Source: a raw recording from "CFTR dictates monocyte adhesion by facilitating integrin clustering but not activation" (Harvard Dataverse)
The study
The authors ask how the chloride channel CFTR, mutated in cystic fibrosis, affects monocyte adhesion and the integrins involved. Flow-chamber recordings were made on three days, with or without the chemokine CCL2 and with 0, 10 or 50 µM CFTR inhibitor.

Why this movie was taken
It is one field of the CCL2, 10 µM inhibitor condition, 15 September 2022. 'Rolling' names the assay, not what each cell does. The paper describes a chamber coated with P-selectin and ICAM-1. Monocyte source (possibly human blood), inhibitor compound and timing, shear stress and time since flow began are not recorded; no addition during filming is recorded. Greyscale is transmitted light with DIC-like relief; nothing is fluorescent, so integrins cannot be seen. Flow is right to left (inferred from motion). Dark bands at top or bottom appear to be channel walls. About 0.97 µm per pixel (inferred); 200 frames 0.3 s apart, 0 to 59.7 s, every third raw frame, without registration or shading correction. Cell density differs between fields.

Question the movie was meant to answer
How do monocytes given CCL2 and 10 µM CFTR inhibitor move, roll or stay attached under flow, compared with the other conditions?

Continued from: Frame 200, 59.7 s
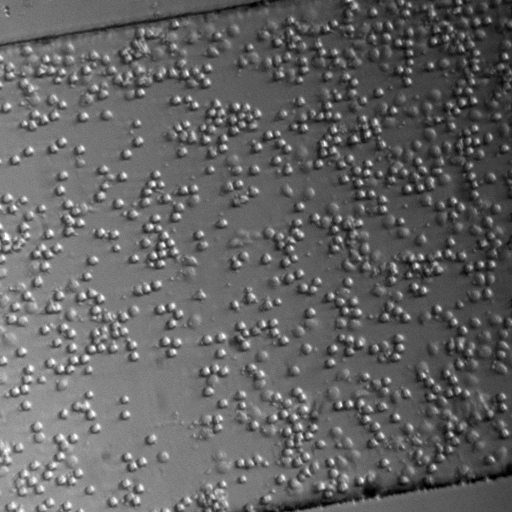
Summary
Monocytes on P-selectin and ICAM-1 stay near the floor while adhesive bonds balance the drag of flow. Throughout the minute, they show three behaviours. About half of the round cells hold, shifting by less than 2 µm over a few seconds; the mid-channel arc's lower holders stay within a few µm for nearly the whole minute, favouring firm arrest. Roughly a fifth to a quarter creep, mostly at 1–5 µm/s with a median near 2 µm/s, as expected of slow selectin-type rolling. Aggregates move in stop-and-go steps, probably because raised cells take more drag through few floor contacts.

Aggregates stall against residents, then release: about 110 µm in 0.6 s at 28.2–28.8 s, a column collapse at 30.6–33.6 s, and a blurred run of about 340 µm at 45.0–46.2 s, peaking near 0.5 mm/s. Rolling cells also catch held ones and build clusters (51.9 and 58.5 s). A few cells were still detaching from a cluster's edge at 59.7 s. The population therefore kept exchanging cells between states without a shift toward general arrest or washout: the holding fraction and creep speed stayed level, and detected cells rose by about a tenth.

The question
This movie answers partly. In the CCL2, 10 µM inhibitor condition, monocytes hold (about half of round cells in every interval), creep, and travel as aggregates that repeatedly brake and release (28.2–30.6 and 45.0–47.7 s). Adhesion under this treatment is therefore neither abolished nor uniformly firm. It does not separate integrin from selectin bonds.

Other fields from the same day give context, not a verdict. About 40–44% of all detected cells stay within 1 µm for 3 s in this field and in a second one of this condition, against about 6% with CCL2 and 50 µM inhibitor, 2% with 50 µM alone and 5% in one untreated field. Those fields hold two to three times fewer cells. In another untreated field, holding falls abruptly at about 20 s, possibly because flow changed. Density and flow could thus produce such differences, and no CCL2 field without inhibitor was compared, so the inhibitor's effect is not isolated. That needs tracked single cells, with aggregates scored separately, across fields matched for flow, day and density.

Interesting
1. Aggregates stall and release repeatedly, and their fragments join other groups. Cell–cell bonds may alter apparent adhesion independently of the coating. The motion is clear; the bonds are uncertain, since crowding could suffice. Test by diluting cells, labelling platelets, and blocking PSGL-1 or β2 integrins.

2. Pale, broad cells mostly stay put while round monocytes slip off or pass them. They could be spread, damaged or dead cells acting as fixed obstacles. Their persistence is fairly certain, their identity is not. Test with a viability dye, interference reflection microscopy and a monocyte marker.

3. Neighbouring monocytes under similar flow differ sharply. About 30% of the strongly contrasted round cells present at 0 s have a cell in essentially the same place almost throughout the minute, while others creep or leave. Monocyte subset, CCR2 level, coating patches, or integrin activation or clustering could explain this; in other work, CFTR-deficient monocytes have a clustering defect with normal activation (PMC13685610). I am confident of the heterogeneity, not its cause. Test with subset and activation-specific integrin antibodies, imaging of integrin clusters and coating, and β2 blockade.

